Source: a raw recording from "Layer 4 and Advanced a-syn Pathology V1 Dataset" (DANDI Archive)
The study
Alpha-synuclein preformed fibrils, which seed Lewy-like aggregates, were injected into mouse primary visual cortex (V1), and neuronal calcium was later imaged there in vivo, in layer 4 (3-6 months after injection) and, in other mice, at an advanced stage of pathology.

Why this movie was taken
One of many runs, made to follow V1 activity; this is a spontaneous run, 4 months after injection, in live Scnn1a-Cre:GCaMP8s mouse 1461. The file does not say whether it received fibrils or was a control. Two-photon imaging of GCaMP8s, mainly in layer 4 excitatory neurons; it brightens when they fire and does not label aggregates. Left: fluorescence, fixed contrast. Right: same field, dF/F above each pixel's 30th percentile in this clip, black 0% to white +56%; fine speckle is noise, embossed edges are tissue motion. The clip covers 0-59.6 s, from raw frames 2045-2644 of 3000 (10 per second), 4 averaged per frame, so 0.4 s per frame and brief events are blurred. Frames were rigidly aligned, smoothed and downsized; bleaching was not corrected. Depth and scale are not recorded; the view may be rotated or mirrored. No stimulus times are given.

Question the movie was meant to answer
Which cells, if any, change in fluorescence during a spontaneous run, when, where, and separately or together?

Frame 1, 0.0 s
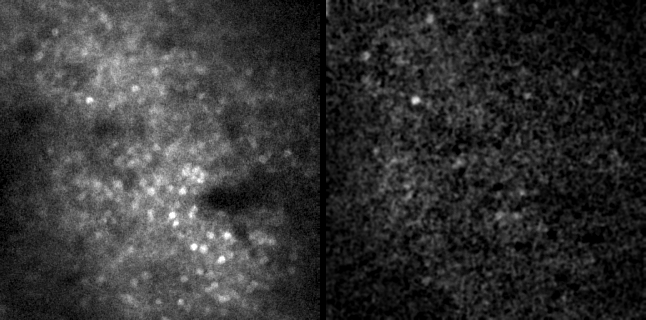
Layer 4 excitatory neurons of V1, the main cortical targets of visual thalamus, fill this field as a dense patch of small GCaMP8s-labelled cell bodies in a diffuse glow, probably their own dendrites and axons. They excite one another and are held in check by local inhibitory cells, which are not the labelled population here. When a neuron spikes, voltage-gated channels admit calcium, GCaMP8s binds it and brightens, and the signal fades as calcium is pumped out. With no stimulus times given, firing here is read as spontaneous, shaped by recurrent input, thalamic drive and arousal. Fibril-seeded alpha-synuclein could disturb that balance, but this mouse's treatment is unknown and aggregates are unlabelled.

The network is now mostly quiet, with sparse firing. One neuron, well away from the large unlabelled gap (probably a blood vessel or its shadow), stands clearly above its own baseline, and a few others, including a pair beside the gap, are faintly raised. Most of the brightest cells, clustered around that gap, barely register in dF/F, so their brightness reflects strong expression or steadily high calcium rather than a transient now. One frame cannot show whether the active neuron's calcium is rising or falling.

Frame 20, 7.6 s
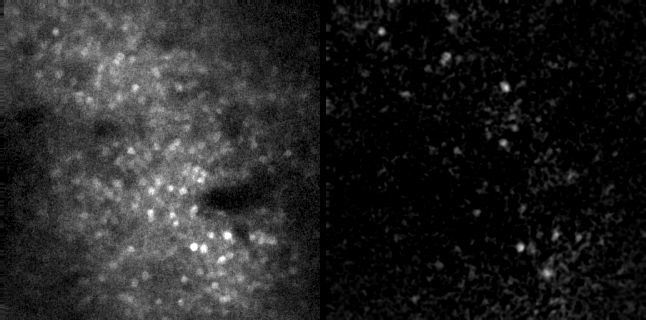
Layer 4 neurons are firing in brief, staggered bouts, with different cells taking turns. The neuron that stood out earlier dims, brightens again near 1.6 s and from 2.8 to 4.0 s, then fades to baseline by the end, which suggests repeated bursts each followed by calcium clearance. Around 5.2 s, a mid-field neuron and one at the gap's upper edge are bright together, but the first falls faster than the second. Another, at the far edge of the patch, stays raised from 4.8 s for over two seconds, probably through repeated spiking. Two neighbouring bright cells below the gap also rise from 4.4 s, and one remains raised, so at least some of the strongly fluorescent cells are active rather than merely rich in indicator. The strongest burst comes late: a neuron well away from the gap, silent until 6.0 s, jumps to about 80% above its baseline at 6.8-7.2 s and is fading by 7.6 s.

The diffuse signal drops across the field near 2.4 s, swells at 4.4 s and again at 7.2 s, and is low now. Shared input to the neuropil could do this, but so could tissue motion or a focus shift, so it is not firm evidence of network synchrony.

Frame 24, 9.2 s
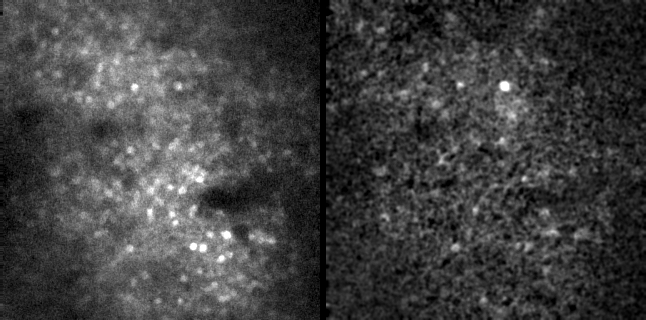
One layer 4 neuron, well away from the gap, fires a second and stronger burst. Its calcium is still raised at 7.6 s after its first burst, holds there for about a second, then climbs steeply between 8.8 and 9.2 s, when its fluorescence nearly doubles over baseline. Such a late jump probably reflects a new run of spikes loading calcium faster than it can be cleared. A smaller neuron on the side away from the gap rises over the same last two frames, hinting at shared drive, though one coincidence cannot establish it. Meanwhile the raised bright neuron below the gap fades nearly to background, as expected once firing slows.

The diffuse signal also climbs across the field from 8.0 s, with a stronger patch beside the active neuron. This could be a wave of input to layer 4 dendrites and axons, perhaps from arousal, but embossed edges at 9.2 s show that the tissue moves too. The neuron's compact, far larger rise is harder to explain that way.

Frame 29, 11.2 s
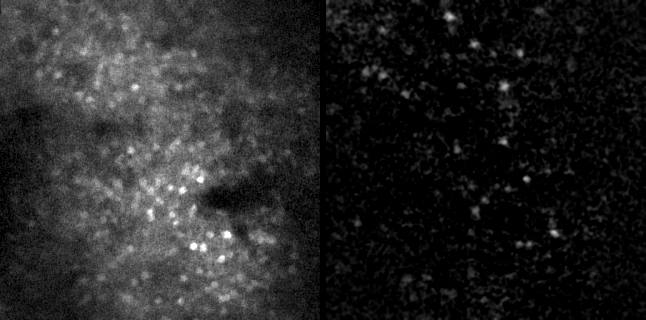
Layer 4 moves from one dominant burst to more distributed firing during a field-wide swell of calcium signal. The strongly active neuron stays near the top of the range through 10.0 s, then fades over about a second, as expected when spiking slows and calcium is cleared. Others take staggered turns: a neuron just below the gap flares at 9.6 s and is lost by 10.4 s, one on the gap's upper edge and one mid-field rise around 10.0-10.4 s, and a strongly fluorescent cell farther below the gap peaks near 10.8 s.

The diffuse signal climbs through 10.0-10.4 s, first mostly below the gap and then more broadly, while the gap itself stays darker. A spreading wave of neuropil input could do this and recruit those cells. However, its collapse across the whole field by 11.2 s is abrupt, so a focus shift may contribute. Several compact cells remain raised despite that drop, supporting real, loosely clustered firing rather than strict synchrony.

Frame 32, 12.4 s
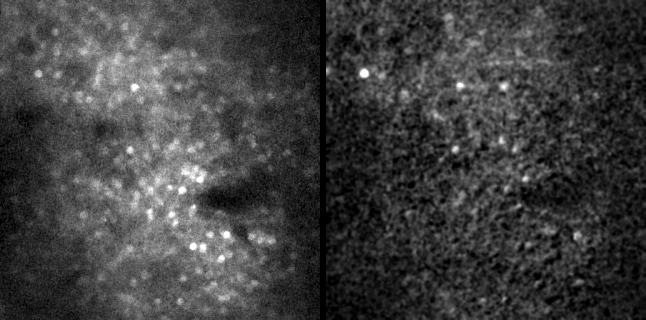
Layer 4 firing passes to a new set of neurons while the diffuse calcium signal rebuilds. A neuron at the outer edge of the patch, far from the gap, is only modestly raised through 11.6 s, brightens at 12.0 s and by 12.4 s is about 90% above its baseline. This steep climb again suggests a burst loading calcium faster than it is cleared. The strongly fluorescent neuron nearer mid-field rises more gradually over the same second, so the two overlap without matching.

Meanwhile, the cell on the gap's upper edge strengthens at 11.6 s and then holds steady, so its calcium entry and clearance are roughly in balance, while the bright one below the gap fades by 12.0 s. Several raised cells at the field's upper end lose contrast against the brightening background rather than dimming.

That background climbs in every frame and ends strongest in the upper part of the field. Renewed neuropil input is possible, but embossed texture below the gap from 12.0 s shows that the tissue is moving as well, so the diffuse rise remains weak evidence of shared drive.

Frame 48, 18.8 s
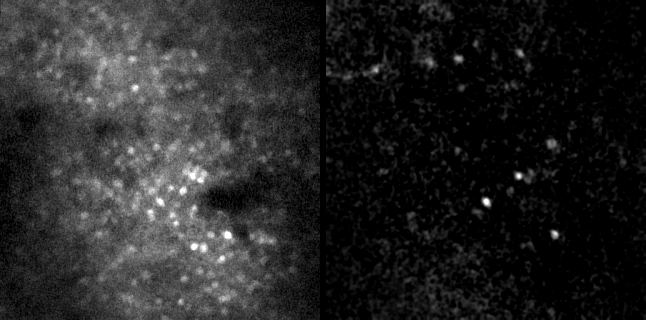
Layer 4 firing shifts from the far edge of the patch to a loose group of neurons around the gap. The outer-edge neuron that peaked at 12.4 s falls to about half by 13.6 s and is lost by 15.6 s. Its fall is slower than its rise, as expected if spiking tapers while calcium is cleared. An adjacent pair at the upper end of the field stands out most at 14.4 s, and another upper neuron flares at 15.2-16.0 s.

Around the gap, the upper-edge neuron dips at 14.4 s and recovers by 14.8 s. Its close neighbour fires abruptly at 16.0 s and becomes the brighter of the two, and a neuron above the gap flares at 16.4 s. A neuron off the gap's blunt end, away from the vessel's mouth, then bursts from 17.6 s, reaching about 65% above baseline at 18.0 s, when a strongly fluorescent one below the gap joins. This staggered recruitment could reflect local recurrent excitation or shared thalamic input.

The diffuse signal swells at 14.8 s and again at 18.0 s, then drops patchily by 18.8 s as input wanes or, possibly, as focus shifts. The compact signals persist through that drop, so they probably reflect spiking.

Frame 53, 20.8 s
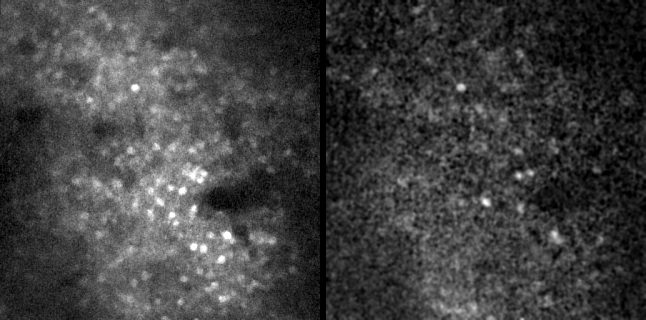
Layer 4 keeps its loose group near the gap active while an isolated neuron in the upper field joins abruptly. The neuron just off the gap's blunt end stays raised in every frame, dipping near 19.6 s and recovering by 20.0 s. In mouse V1, jGCaMP8s signals typically fall by half in well under a second once a response ends [PMC10060165], so this neuron is probably still spiking repeatedly. At the gap's upper edge, two neighbours trade prominence: one leads at 18.8 s, the other at 20.0 s, and they are similar by 20.8 s. They may share input but fire at different moments, although a small tissue shift could exaggerate the swap.

The upper-field neuron is faint at 19.6 s, climbs through 20.0 s, stands out sharply by 20.4 s and has lost little by 20.8 s, so its firing has not clearly stopped.

The diffuse signal nearly vanishes at 19.2 s, then rebuilds, ending strongest below the gap. The compact signals do not follow it uniformly, so a single field-wide drive or focus shift cannot explain them all.

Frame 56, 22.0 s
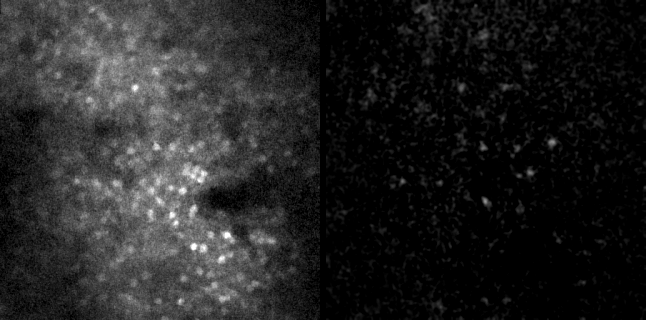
Layer 4 activity keeps changing hands as the diffuse calcium signal drains away. The strongly fluorescent neuron below the gap fades by 21.2 s and is lost by 21.6 s, while a neuron on the side of the patch away from the gap flares at 21.2 s and then weakens. A mid-field neuron and one above the gap stand out most at 21.6 s, and the latter is among the clearest signals left at 22.0 s. Such offset onsets again suggest individual bursts rather than one synchronous volley. The upper-field neuron stays bright through 21.2 s before fading, and the persistent one off the gap's blunt end is still raised.

The diffuse signal eases until 21.6 s, then collapses within 0.4 s, most completely in the lower field. Neuropil input may be waning, but that last step could also be a focus shift. Because cells dim with it, their final drop cannot be read simply as calcium clearance.

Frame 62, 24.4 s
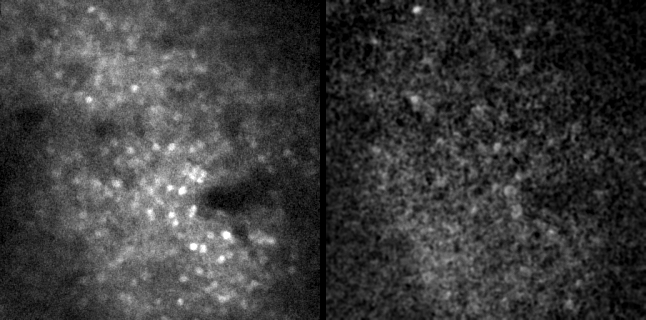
Layer 4's loose group around the gap winds down, and firing passes to neurons in the upper field. The neuron off the gap's blunt end weakens from 22.4 s and is lost by 23.2 s, ending its long bout. The one above the gap fades over the same second. A mid-field neuron peaks at 22.4 s, fades, then recovers at 24.0 s, and by 24.4 s a close neighbour is the clearer of the two.

A neuron at the upper edge of the field is inconspicuous at 22.4 s, jumps by 22.8 s and stays raised to 24.4 s, probably by repeated spiking. It brightens while the surrounding signal is near its lowest, so field-wide input is not needed to explain it. A second upper neuron joins only at 24.0 s.

The diffuse signal returns abruptly at 23.6 s, recedes beside and below the gap at 24.0 s, and is widespread by 24.4 s. Two cells beside the gap then look ring-like, which could be cytoplasmic calcium around a dim nucleus or a focus shift, so their firing is uncertain.

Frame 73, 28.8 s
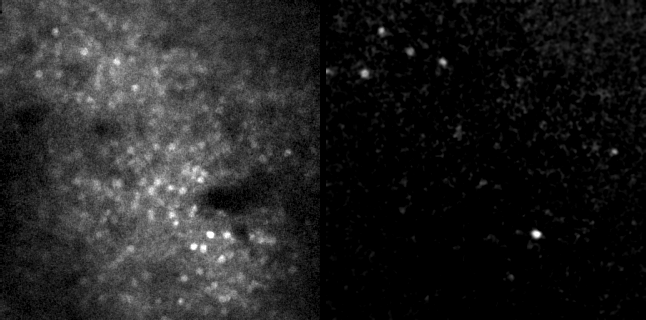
Layer 4 passes through its strongest field-wide swell so far, then several neurons, far apart, start firing within the same 0.4 s as the background drains. The upper-field neuron already active brightens further until 26.0 s, then fades. By 26.0-26.4 s a mid-field neuron and one at the gap's upper edge stand out, and at 26.4 s two adjacent neurons below the gap join as the diffuse signal peaks there. Shared neuropil input could recruit them, though tissue shift around 26.4 s may add to the swell.

One of that lower pair is lost by 27.2 s. The other weakens, then jumps back to the top of the range at 27.6 s, and two upper-field neurons jump in the same frame, each to about 50% above baseline. Such a coincidence, with little change in the diffuse signal, suggests a brief shared drive to a few cells, though chance cannot be excluded. A third upper neuron has been raised since 26.4 s, and a fourth joins at 28.4 s. They hold or fade only slowly while the background falls almost to nothing by 28.8 s, so they probably reflect spiking. The background's fall could be reduced network input or a focus shift.

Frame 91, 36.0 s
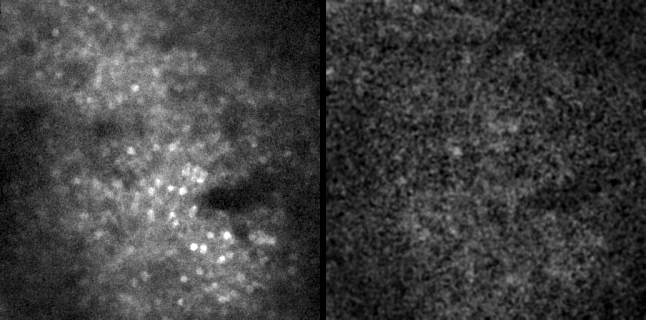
Layer 4 moves from sparse, staggered firing against a quiet background to a field-wide calcium signal with few distinct active cells. The dominant neuron below the gap is weaker by 30.0 s and nearly lost by 31.2 s, consistent with spiking tapering off and calcium being cleared. A neighbour is raised by 30.0 s, faint at 31.2 s, clearer again at 32.4-33.6 s and inconspicuous by 34.8 s, probably through repeated spiking. Another neuron, beyond the small dark spot below the gap, fires briefly at 32.0-32.8 s.

The upper-field group breaks up unevenly: one member brightens to 30.8 s and then fades, while another weakens by 30.4 s and recovers by 32.0 s. They therefore probably fire semi-independently, even if they share input.

The diffuse signal returns at 31.6 s, favours the lower field at 32.4 s, and collapses by 33.6 s. At 34.0 s almost every cell and the neuropil fall below their usual level, the deepest drop so far, and partly rebound within 0.4 s. So brief and general a dip is more likely a focus or imaging change than a silencing of every neuron. The signal then spreads everywhere by 36.0 s, with a mid-field neuron modestly raised within it. Arousal or thalamic input could drive this swell, but a focus shift remains possible, and few compact cells rise with it.

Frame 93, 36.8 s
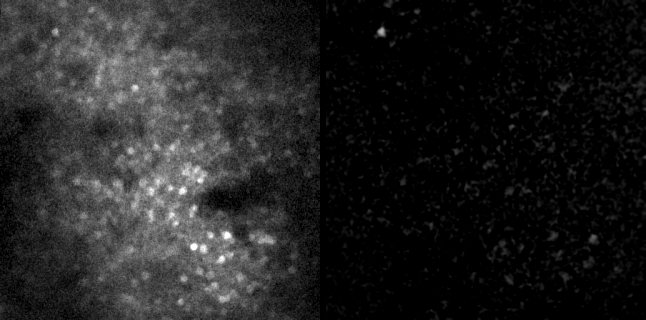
Layer 4 falls from the field-wide swell to near silence in under a second, while one upper-field neuron fires against the trend. That neuron does not stand out at 36.0 s, roughly doubles its rise by 36.4 s and holds that level at 36.8 s, when it is also visibly brighter in raw fluorescence. Its calcium loads and stays up while its surroundings dim, so its own spiking is the likeliest cause.

A strongly fluorescent neuron below the gap shows briefly at 36.4 s and is only faint by 36.8 s, whereas one beyond the small dark spot becomes slightly clearer. The mid-field neuron raised at 36.0 s is nearly lost by 36.4 s, but its fall cannot be separated from the general dimming.

The diffuse signal drops in two quick steps across the patch. Input to the neuropil may have stopped, with GCaMP8s following calcium down, but so broad a collapse could equally be a focus shift.

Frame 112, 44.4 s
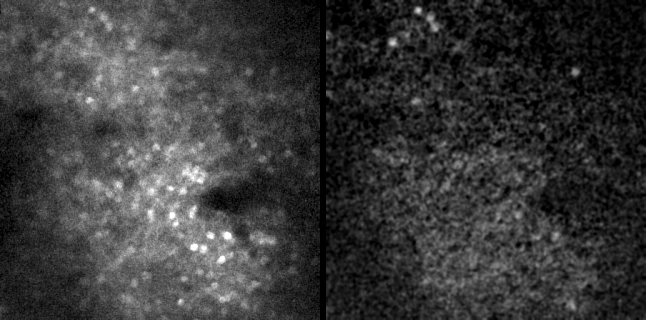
One layer 4 neuron at the upper edge of the field takes over with two successive bouts while most of the network stays quiet. The upper-field neuron from 36.8 s is nearly lost by 38.0 s, when this separate one jumps from baseline to about 65%. Its calcium then decays over 1.6 s, almost to baseline by 39.6 s, as expected if spiking tapers off. It fires again from 40.0 s, reaches over 80% at 41.2 s and peaks once more at 42.8 s. At 42.0 s it is almost the only signal left, so repeated spiking, not field-wide input, probably sustains its calcium. It weakens from 43.6 s, suggesting its firing is tapering.

A neuron on the far side below the gap is raised from 40.0 to 41.6 s and barely visible at 42.0 s. By 43.2 s several upper-field neurons join; one in the lower part of that group then fades while others persist to 44.4 s, when an isolated neuron at the patch's outer side also appears.

The diffuse signal nearly vanishes at 39.6 s, the clip's darkest moment so far, and again at 42.0 s, swelling between and again at 42.8 s, first in the upper field. It drops by 43.6 s and returns by 44.4 s, strongest in the lower field. Changing neuropil input could produce this, but a focus or imaging change fits the briefest, field-wide dips better.

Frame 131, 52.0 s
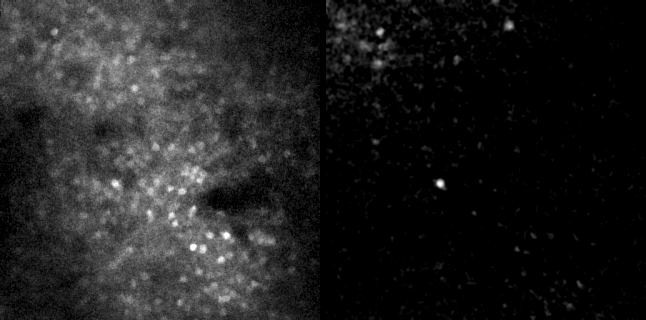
Layer 4 recovers from near silence into its longest sustained swell, about five seconds, with one of the clip's clearest clusters of joint firing, which then narrows to a mid-field neuron. That neuron switches on at 46.4 s, holds near half above baseline, bursts again at 48.8 s to over 80%, and is still bright at 52.0 s as its surroundings go dark. More than five seconds of strong signal suggests repeated spiking.

From 48.8 s a neighbour toward the gap joins that burst, and by 49.6 s two strongly fluorescent neurons below the gap are also bright. The diffuse signal was already up from 46.4 s, when these cells were inconspicuous or only faintly raised, so it cannot alone explain their rise. Shared thalamic or recurrent drive could. They fade unevenly: by 50.8 s one lower cell is almost lost while the other persists.

In the upper field, an outer neuron leads from 46.4 s, an adjacent pair at the patch's outer side peaks at 47.2-48.0 s, and another neuron flares at 50.4-51.2 s. The diffuse signal collapses by 44.8 s, returns at 46.4 s, and then falls across the field in a single 0.4 s step at 51.6 s, sparing the mid-field and flaring cells; waning input or a focus shift could do this.

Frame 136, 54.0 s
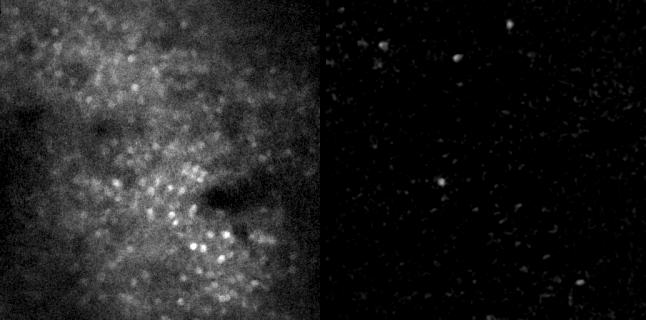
Layer 4 returns to sparse, staggered firing as the mid-field neuron's long bout winds down. That neuron holds near the top of its range through 52.4 s, dims stepwise from 52.8 s and is still modestly raised at 54.0 s. So slow a decline probably reflects tapering spikes rather than clearance alone. In the upper field, one neuron is only faint until it jumps by 53.2 s, also brightening in raw fluorescence, then fades over the next two frames, like a short burst. A nearby upper-edge neuron instead stays raised throughout, strongest from 52.4 to 53.6 s, so the two overlap without matching. In the corner, one cell fades as its neighbour brightens at 52.4 s.

The diffuse signal shifts from the upper corner to the lower field by 52.8 s, where one neuron stands out briefly, then spreads and collapses by 53.6 s. A travelling wave of neuropil input could do this, but so could a tilting or shifting focal plane. Several compact signals outlast the collapse, supporting real spiking.

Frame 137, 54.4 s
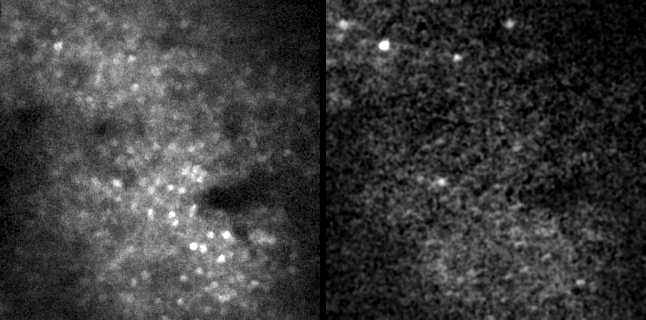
One upper-field layer 4 neuron, toward the corner of the field, fires a strong new burst while two other active upper-field cells stay raised. It is modestly raised at 54.0 s and is nearly 90% above its baseline by 54.4 s, also standing out more in raw fluorescence. That gain far exceeds the surrounding rise, so its own spiking probably loaded the calcium. A neuron nearer the corner switches on in the same 0.4 s, from almost nothing to about 50%, perhaps through shared local input, although two frames cannot show that. The other two upper-field neurons brighten only about as much as the background around them, so neither shows a clear new burst, and their calcium is not visibly clearing either.

The diffuse signal returns across the field within 0.4 s, strongest below the gap, but few lower cells stand out within it. Renewed neuropil input or a focus shift could cause this. The mid-field neuron's slight brightening is no larger than that swell, so it is not evidence of a renewed burst.

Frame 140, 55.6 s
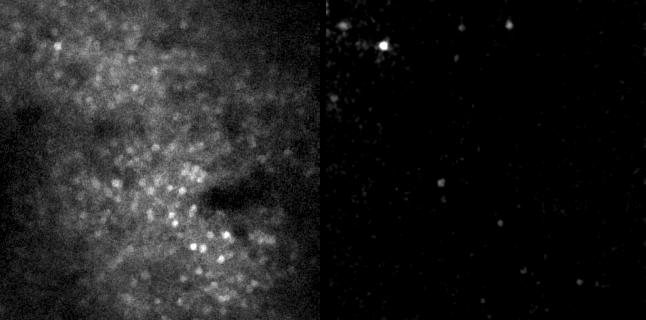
Layer 4 loses its field-wide calcium signal while one upper-field neuron, toward the corner, stays strongly active. Its fluorescence peaks at about 110% above baseline at 54.8-55.2 s, beyond the displayed range, and is down to about 80% by 55.6 s, so its spiking may be easing, although the surroundings dim too. The corner neuron that joined it peaks at 54.8 s and has halved by 55.6 s, so the two share this bout closely.

The upper-edge neuron keeps nearly the same signal through 55.2 s as its background darkens, which points to continued spiking. The other upper-field cell fades steadily and is nearly lost by 55.6 s, as expected when firing stops and calcium clears.

The mid-field neuron remains modestly raised. A close neighbour joins at 54.8 s and is almost lost by 55.6 s, like a short burst, although embossed texture at its onset means movement may contribute.

The diffuse signal collapses in two steps from 54.8 s, lingering only near the upper corner. Neuropil input may be waning there last, but a tilting or shifting focus fits too.

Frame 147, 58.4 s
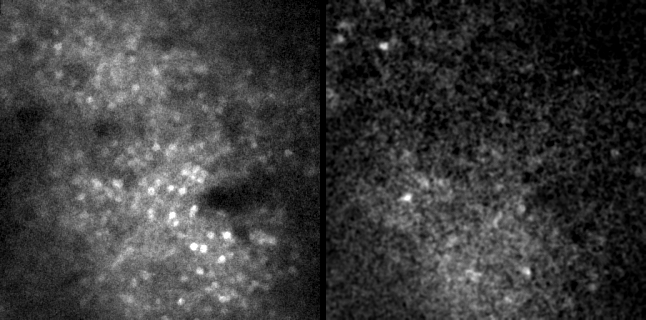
Layer 4 passes from near silence into a renewed swell of calcium signal as the upper-field neuron's long bout winds down. That neuron is still very bright at 56.0 s, when almost everything else is dark, then dims gradually to 57.6 s and recovers slightly with the background at 58.0-58.4 s. A brief burst would usually clear sooner, so its spiking probably tapered off rather than stopping at once. The upper-edge neuron lingers faintly and is lost by 57.6 s, and the mid-field one is almost gone by 56.0 s.

On the side of the patch away from the gap, a different neuron appears at 58.0 s and brightens further by 58.4 s, when a lower-field neuron also becomes clear. Both exceed the surrounding rise, so they are probably firing, perhaps recruited by shared input.

The diffuse signal returns weakly below mid-field at 56.4 s, recedes, then builds from 57.6 s to end strongest in the lower field. Arousal or thalamic input to the neuropil could drive it, but curved edges near the gap at 58.4 s suggest tissue movement or a focus shift may also contribute.

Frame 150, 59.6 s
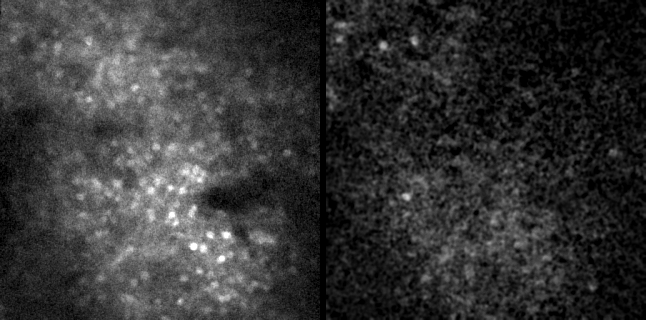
Layer 4 ends the clip as it has mostly behaved, with a few neurons firing in separate, overlapping bouts while the diffuse calcium signal rises and falls around them. The neuron on the side away from the gap dims by 58.8 s and then holds to the end, so it is probably still spiking, though less than at first. A close neighbour stands out best at 58.8 s, perhaps a brief shared burst. The lower-field neuron holds through 58.8 s, then fades into the background by 59.6 s, as expected when calcium clears.

In the upper field, a neuron beside the long-active one is faint at 58.8 s and clearly raised by 59.2 s, against a dark background, so its own spiking is likely. The long-active cell dims to 59.2 s; its slight gain at the end is little more than the rise of the background around it, so it does not show renewed firing.

The diffuse signal drops by 58.8 s, most completely in the upper field, and only partly rebuilds. Waning neuropil input or a focus shift could do this, so widespread synchrony remains unproven, whereas staggered single-cell activity is well supported.

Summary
Layer 4 excitatory neurons receive visual thalamic input and excite one another, while unlabelled inhibitory cells restrain them. Spiking admits calcium, GCaMP8s brightens, and the signal fades as calcium is cleared.

Here the network mostly fired sparsely, with active cells changing every second or so. One neuron far from the dark gap, probably a vessel, burst strongly at 6.8 s and again at 9.2-10.0 s, and another did so at the patch's outer edge at 12.4 s. A loose group around the gap was active at about 16-22 s. At 27.6 s one neuron below the gap and two in the upper field jumped within the same 0.4 s. An upper-edge neuron dominated at 38-44 s in two bouts, a mid-field cluster was active together near 49 s within a five-second swell, and an upper-field neuron fired a long bout from 54.4 s. A diffuse signal, probably neuropil, repeatedly swelled and collapsed, with brief field-wide dips at 34.0, 39.6, 42.0 and 56.0 s, but focus shifts could contribute.

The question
The movie answers partly. Individual neurons clearly change, at different times and places. Compact signals lie around and below the gap at 18.8 s, mainly in the upper field plus one cell below the gap at 28.8 s, at scattered sites at 54.0 s, and in the upper field and mid-patch at 59.6 s. Onsets are mostly staggered, though small groups sometimes rise together (27.6 and 48.8 s). Cells that stay bright against a dark background, as at 28.8 and 36.8 s, best support real firing.

Whether the whole network synchronises is unresolved. With each cell's local surround subtracted, pairs among 141 of the brightest cells correlate only weakly (mean about 0.06, against zero when time-shifted), and no more rise together than chance predicts. The diffuse signal is shared far more widely (about 0.87 between patches), as V1 neuropil is elsewhere [PMC5519560]. Sideways tissue shifts account for only about an eighth of its variation, but movement in depth cannot be measured here. Runs from other mice show similar swells, so they are not peculiar to this animal, and the movie cannot link activity to alpha-synuclein.

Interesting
1. Some neurons stay raised for several seconds (mid-field, 46.4 to about 55 s; upper field, from 54.4 s), while others flash for about a second. Repeated firing is likelier than slow indicator decay, since jGCaMP8s in V1 falls by half in a median 0.14 s after a stimulus ends [PMC10060165], although large calcium loads may clear more slowly. I am confident of the durations, less so of the cause. Cell-attached recording during imaging, compared between fibril and control mice, would test it.

2. Nearby neurons are sometimes active together yet peak and fade separately, as in the upper field at 26-32 s. The weak pairwise correlations here hardly fall with distance, which fits a small shared input, or incompletely removed neuropil, better than tight local clusters. Repeating the measure over the full run, with pupil and running recorded, would separate these. In another mouse cortex, fibril seeding raised spontaneous activity, and raised synchrony only during whisking [PMC8643497], so behaviour matters.

3. Several strongly fluorescent cells near the gap stay bright in raw fluorescence but are often dark in dF/F. High expression is likeliest; raised resting calcium or poor cell health is possible, and my confidence is low. A co-expressed static red marker, lifetime-based calcium imaging and later staining for phosphorylated alpha-synuclein could separate these.

